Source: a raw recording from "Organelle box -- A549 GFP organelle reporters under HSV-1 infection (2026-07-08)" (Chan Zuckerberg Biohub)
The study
Live A549 human lung adenocarcinoma cells, each well carrying one GFP-tagged organelle marker, are left uninfected or given mCherry-tagged herpes simplex virus 1 (HSV-1) at MOI 3 and imaged on a spinning-disk confocal.

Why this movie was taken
It is one field of a collection recording organelles with and without infection; for this marker there are 32 infected fields (wells B3, C3) and 18 uninfected ones (A3, D3). It was not chosen for what it shows and may be uneventful. This well received virus. Top left: GFP-TOMM70, mitochondrial outer membrane, a maximum projection that may not span the whole cell depth. Top right: label-free phase, one plane. Bottom left: the virus's mCherry, which marks infected cells by filling them, one plane. Bottom right: Hoechst (DNA), one plane. Seven frames, at 0, 3, 6, 9, 12, 15 and 18 h after virus was added; 0.351 µm per pixel. Cells can move, divide or detach unseen between frames. Fluorescence is shown at gamma 0.7 with fixed contrast, and the brightest parts can saturate; bleaching, drift and focus are uncorrected. Fields of one well may overlap.

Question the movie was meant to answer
What, if anything, happens to the mitochondria, cell shape, nuclei and viral mCherry signal over 18 h after virus is added?

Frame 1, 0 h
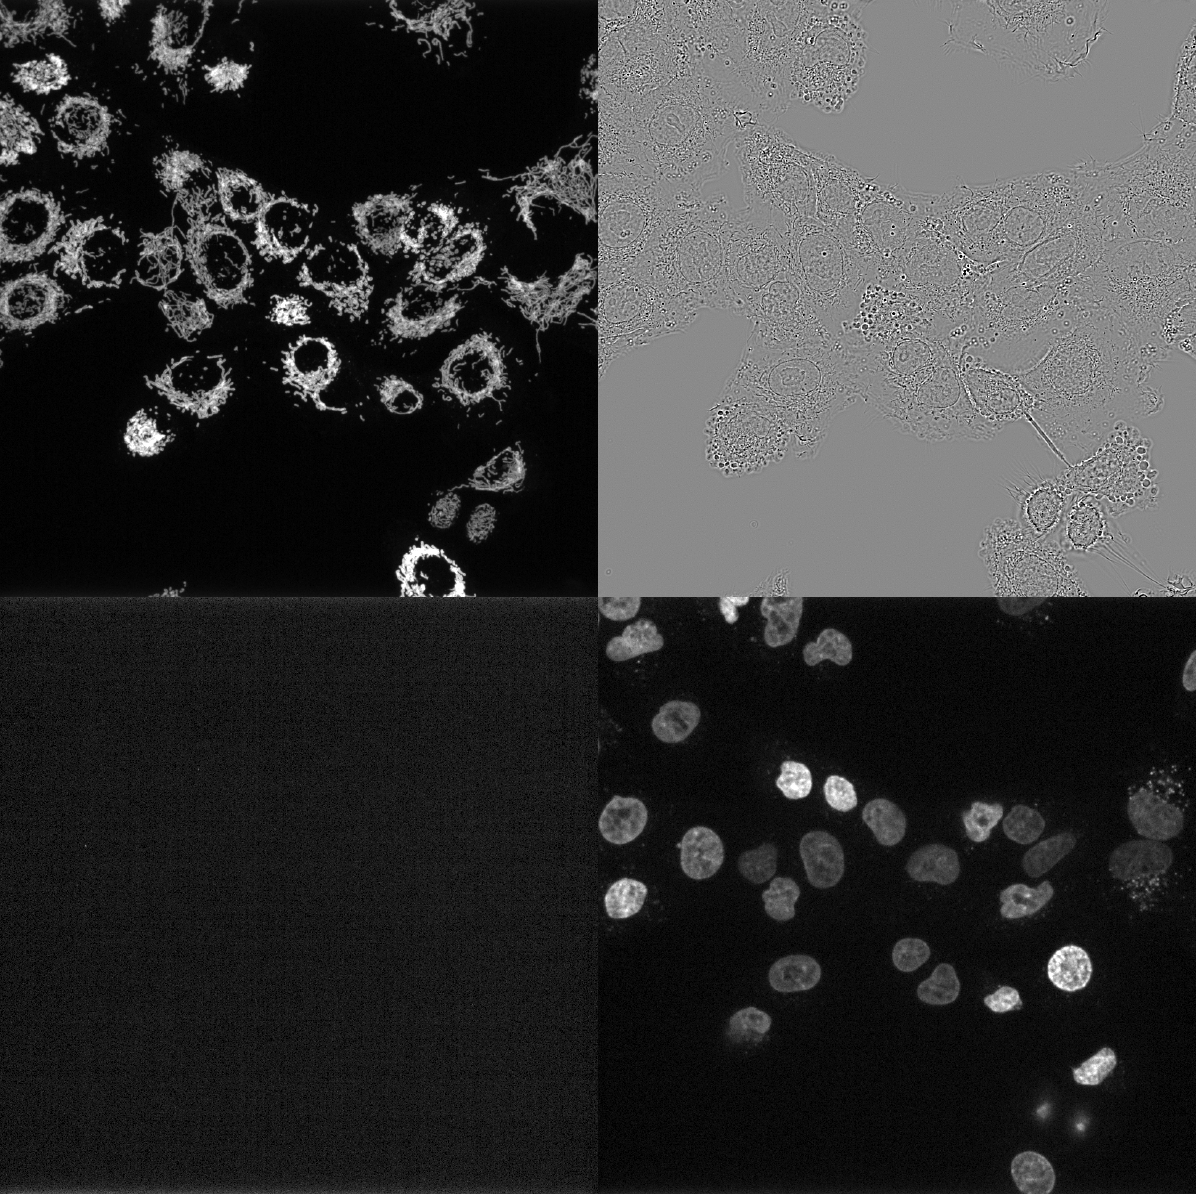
These A549 cells form a loose epithelial island, and each cell keeps its mitochondria as a dynamic network that fuses, divides and travels along microtubules. TOMM70 is an outer-membrane receptor that helps import proteins, so its GFP tag outlines the organelle but does not report membrane potential or ATP output. HSV-1 is known to deliver its DNA to the nucleus, express genes in successive waves, replicate in nuclear compartments that push host chromatin aside, and rearrange the cytoskeleton. The experiment asks whether mitochondria and cell shape change as that programme runs.

At 0 h there is no sign of viral gene expression: mCherry is at background in every cell, as expected before the virus has had time to make the reporter. Most cells are spread flat, with filaments and short tubules ringing the nucleus; two large cells at the island's edge have long, extended tubules. Nuclei are mostly smooth ovals, some lobed, with dark areas that are probably nucleoli. The population is already mixed. Some cells are compact and vesicle-rich with densely packed mitochondria, and two small, rounded neighbours, their DNA out of focus, may be recent daughters. Rounding or clumped mitochondria seen later therefore cannot automatically be blamed on virus.

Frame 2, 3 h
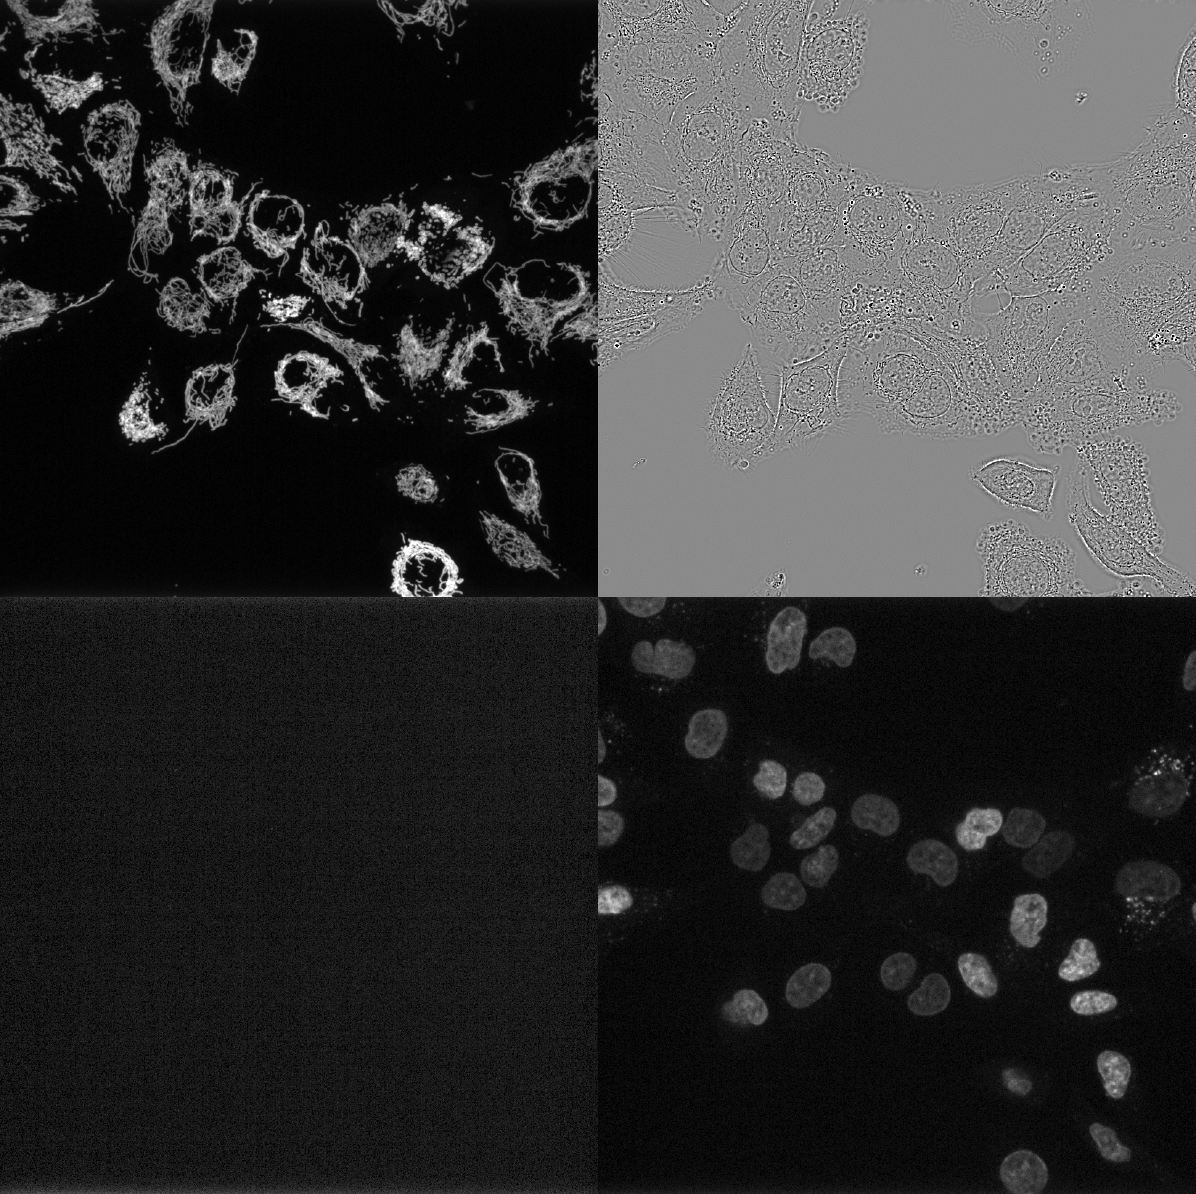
The mitochondria have shifted toward a more fused, extended state: in many cells, the short tubules of 0 h are now longer, thinner filaments, some running out along narrow cell extensions. Fusion outpacing division, plus transport along microtubules, would explain this. Three uninfected fields examined show no such shift over the same 3 h, while two other infected fields do, so an early response to the virus or its inoculum is more likely than recovery from imaging. HSV-1 elongates and branches mitochondria in other cells (PMC9262197). The response is uneven, since a few bright cells keep short, clumped mitochondria.

Viral mCherry is still at background, so infection cannot yet be assigned to any cell, though entry and early gene expression below detection remain possible. Nuclei show no obvious chromatin displacement.

The epithelium is still motile and cycling. Cells have elongated and rearranged, and where one large nucleus with coarse, bright chromatin lay at the island's lower edge, two smaller nuclei now sit, each with far less DNA signal, consistent with an unseen division. One of the small rounded neighbours appears to have spread into an angular cell, which fits re-spreading daughters, although tracking across 3 h is uncertain.

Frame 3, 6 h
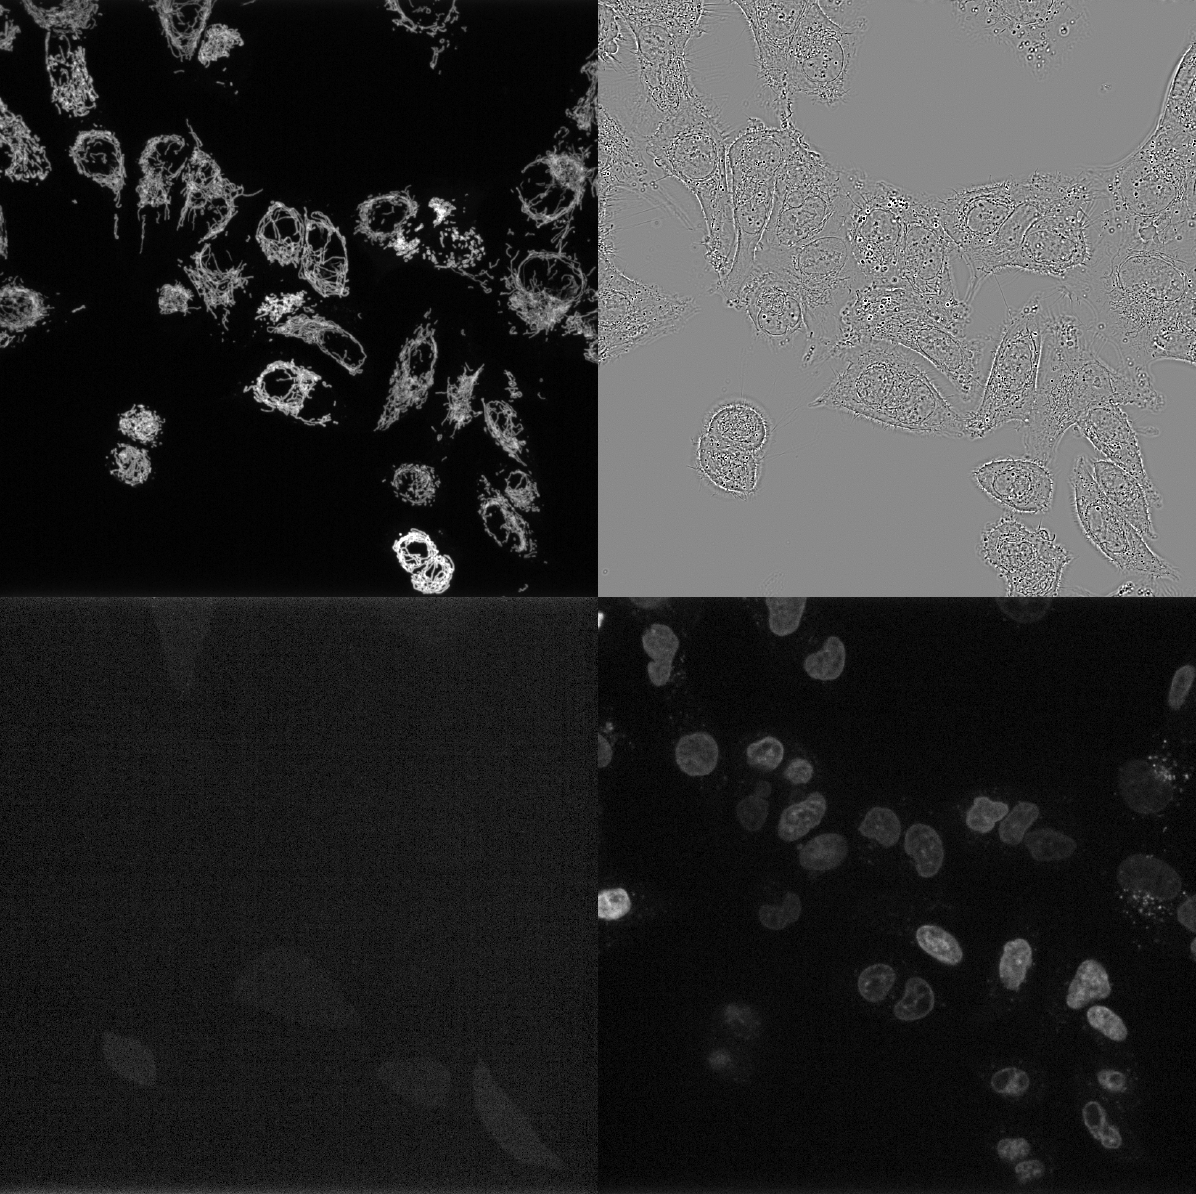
Infection has now crossed the detection threshold in part of the population: mCherry faintly fills about six cells, so viral gene expression became visible between 3 and 6 h. The lag and unevenness probably reflect differences in virus dose and entry time; unlit cells may still be infected.

Several reporter-positive nuclei, including both in the binucleate cell at the island's lower edge, now have a Hoechst-bright rim around a darker interior. That fits growing replication compartments pushing chromatin outward, though nucleoli or focal plane could contribute.

Mitochondria do not yet follow the reporter. The binucleate cell keeps a tubular network, while the cell with scattered mitochondrial fragments at the island's upper edge shows no clear mCherry and already had short, swollen mitochondria at 0 h. Two spread neighbours below the island appear to have retracted into touching, rounded cells, their networks compacted; only one is visibly positive, so infection alone may not explain it. The brightest TOMM70 cell is replaced by two smaller mitochondrial rings and nuclei, suggesting unseen division.

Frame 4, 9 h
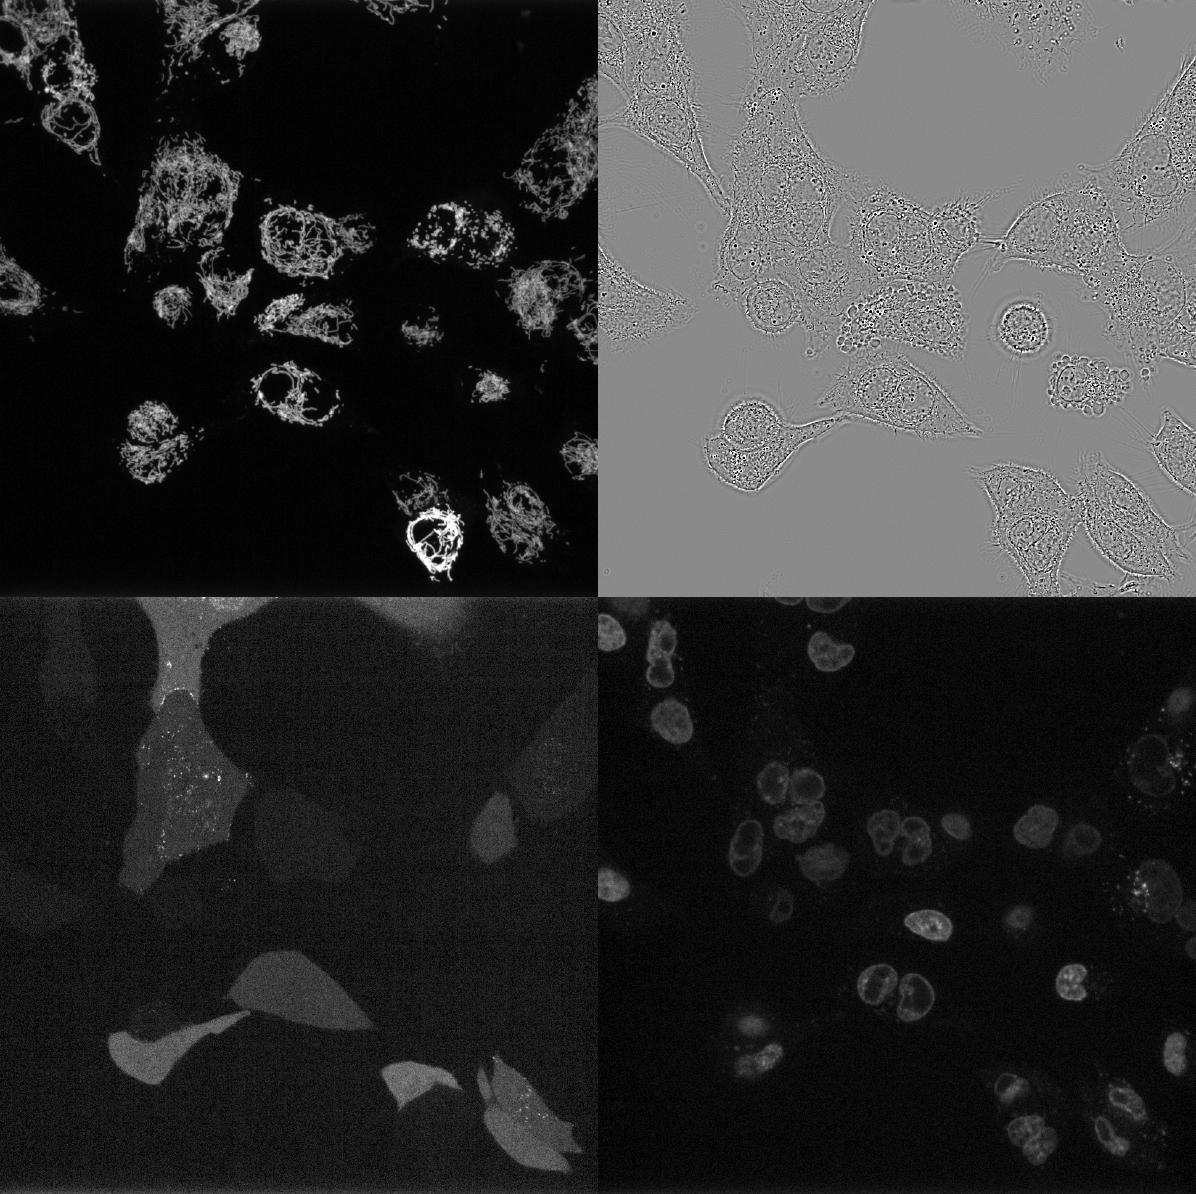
Viral expression is accelerating and spreading through the island: reporter-positive cells have brightened strongly since 6 h and others have joined them, still very unevenly. Reporter puncta appear for the first time, scattered through the cell with clustered nuclei and lining its contact with the cell above; they could be virions, endosomes or reporter aggregates. Nuclei of the binucleate cell have enlarged while keeping a chromatin rim, strengthening the case for expanding replication compartments.

Some infected neighbours may be fusing. Three nuclei now cluster within one mCherry-filled outline and a shared-looking mitochondrial network, where separate cells lay before. The central pair also looks merged. HSV-1 glycoproteins can drive such fusion, but crowding or overlap could mimic it.

Mitochondria respond differently from cell to cell. The positive binucleate cell keeps long tubules, though with gaps in its ring, while swollen fragments surround both nuclei of a neighbouring pair, only one clearly positive. Several mCherry-dark cells have rounded or retracted with blebbed edges, perhaps from undetected infection, stress or, for the smooth round cell, mitosis.

Earlier rounding was partly reversible: one of the touching pair is strongly positive yet has re-spread a long process. The brightest cell's two mitochondrial rings now look like one around two nuclei, so its division was perhaps incomplete.

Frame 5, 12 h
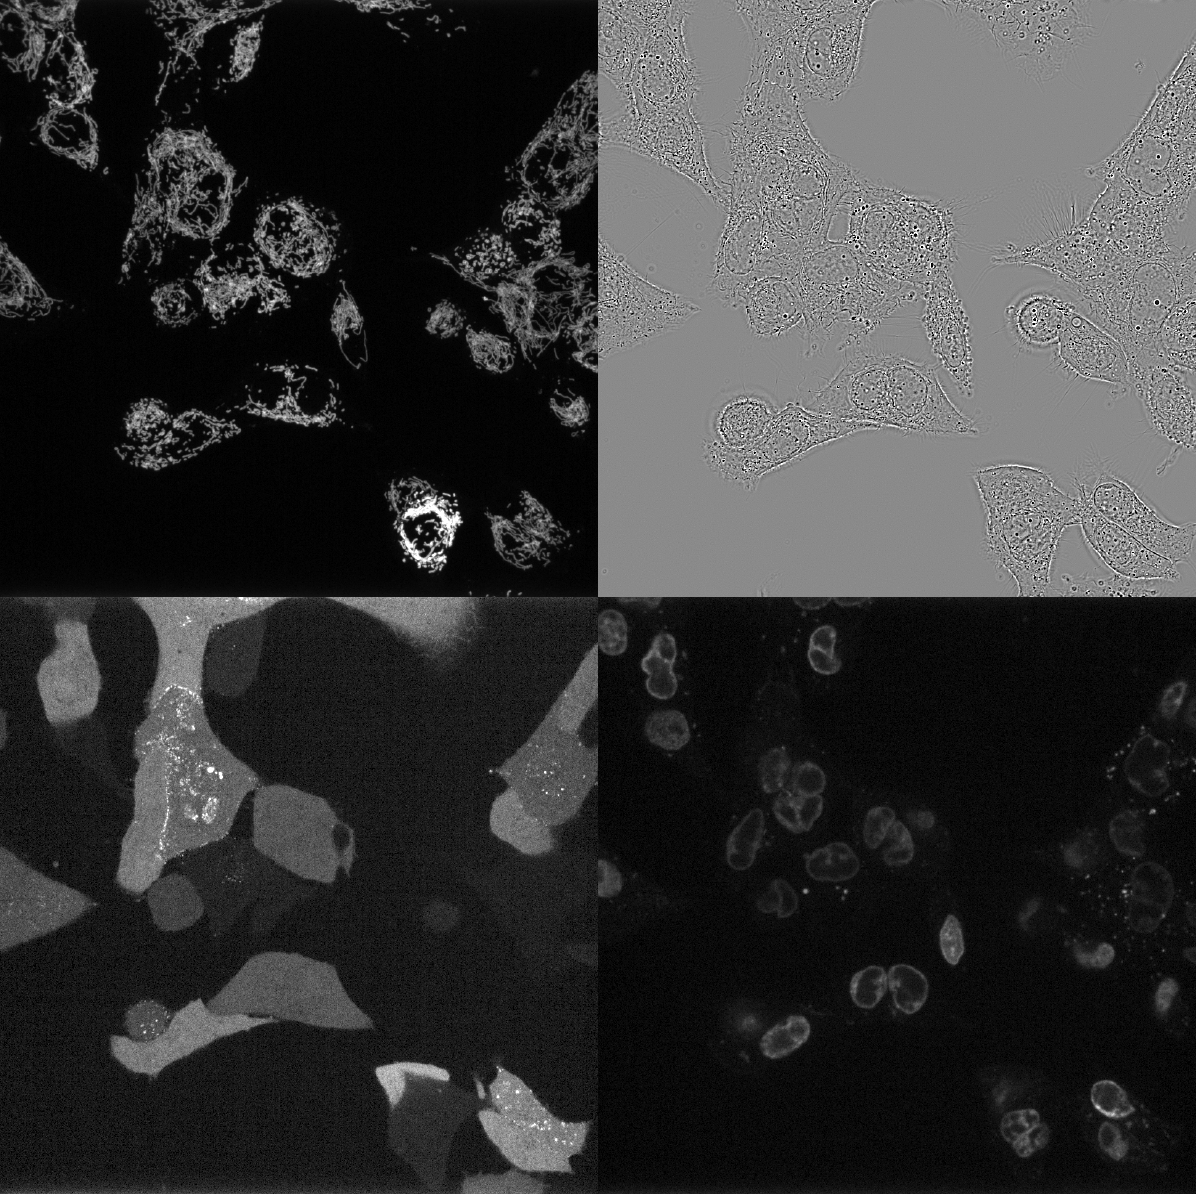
Infection has now reached most of the island, and mitochondrial division appears to be outpacing fusion in many infected cells. The binucleate cell's long tubules have broken into short pieces, gathered mostly along one side of its swollen, chromatin-rimmed nuclei. The brightest TOMM70 cell also fragments, with its mCherry only weak. The link is not strict, since the strongly positive pair nearby keeps filaments. A mCherry-dark spindle cell, however, retains a long mitochondrial loop.

Of the blebbed, mCherry-dark cells seen at 9 h, one appears to have re-spread, so its retraction was probably reversible stress. The other has probably become the spindle cell, judged by its bright nucleus close to the same place, and remains narrow with a beaded edge. The smooth round cell stays round and is now faintly positive, making ordinary mitosis less likely.

Reporter puncta have multiplied around the clustered nuclei and now form a beaded line along the contact with the strap-like neighbour. HSV-1 is known to direct virions to junctions, but reporter aggregates or endosomal accumulation are alternatives. Differing mCherry levels across these borders refine the 9 h fusion idea: the three clustered nuclei may share a cell, but the flanking cells remain separate.

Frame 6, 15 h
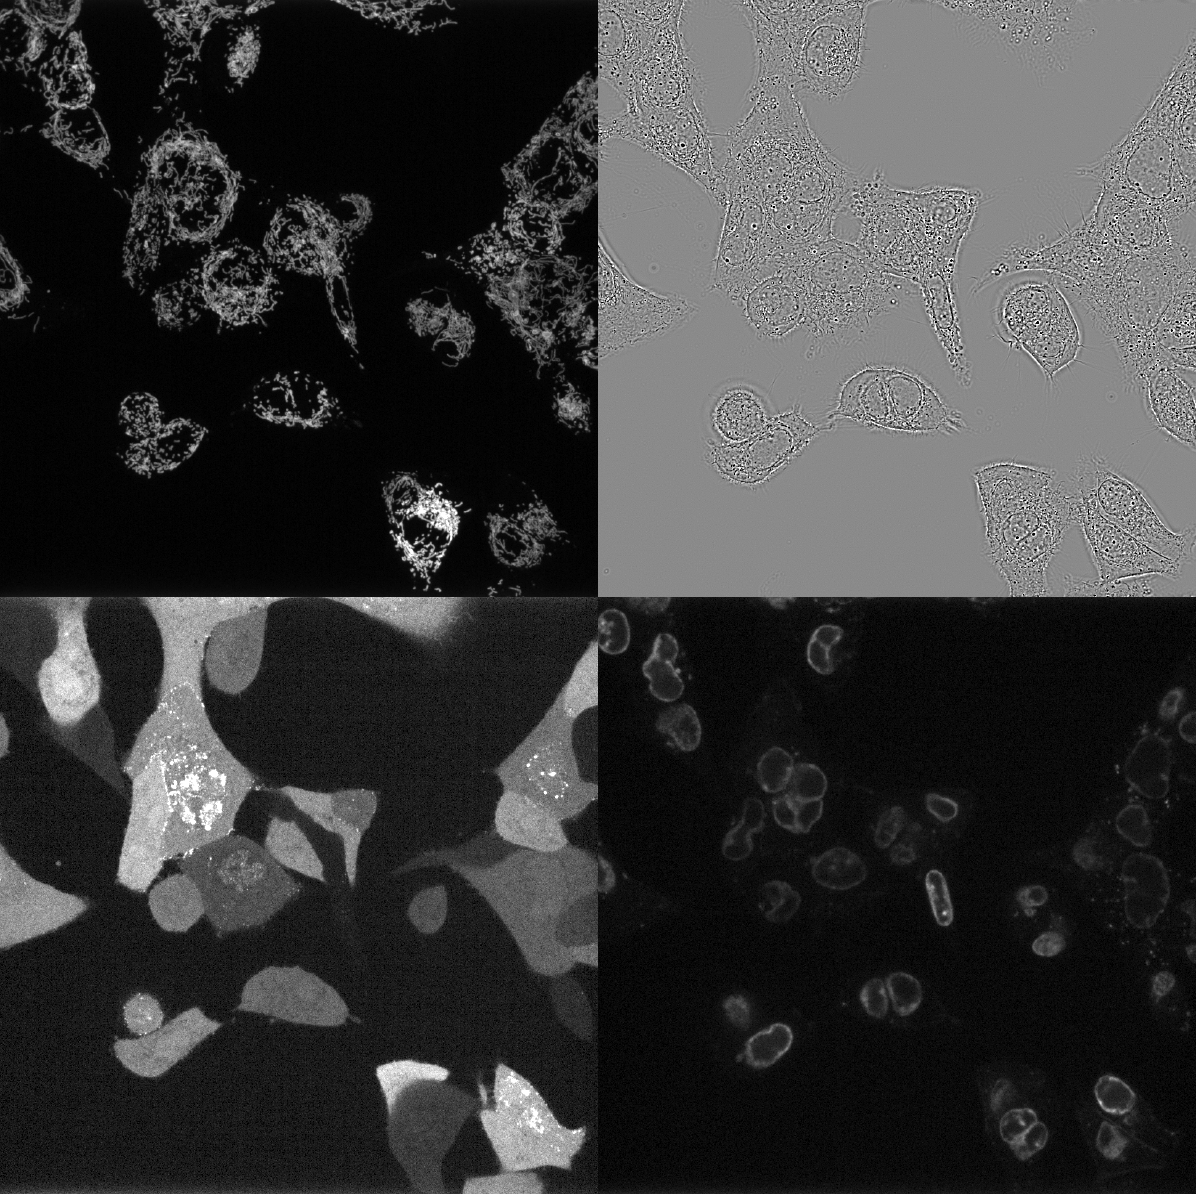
Infection is now in its late phase in most cells. Viral mCherry has brightened further, and a large, previously dark cell in the neighbouring cluster has lit up. Reporter puncta around the clustered nuclei have coalesced into large masses, and similar ones appear over the nucleus of the cell just below, whose scattered mitochondria have gathered into a perinuclear ring. Virion or glycoprotein build-up in secretory membranes could explain this, as could reporter aggregates.

The spindle cell's nucleus has changed from uniform chromatin to a bright rim, though its mCherry is barely detectable and its mitochondria remain filamentous. Nuclear remodelling there probably precedes strong reporter expression and mitochondrial fragmentation, so weak mCherry does not mean uninfected. This cell has probably extended across the vesicle-rich central pair: a dark band continuous with it now divides the pair's mCherry into narrow bright parts, and the pair's nuclei fade from the focal plane.

Adhesion is weakening in places. The binucleate cell has contracted from about 980 to 570 µm², leaving short retraction fibres, its fragmented mitochondria drawn around both nuclei. The smooth round cell and the re-spread neighbour touching it at 12 h now share one outline, but they keep two nuclei and mCherry fills only part of it, favouring overlap over fusion.

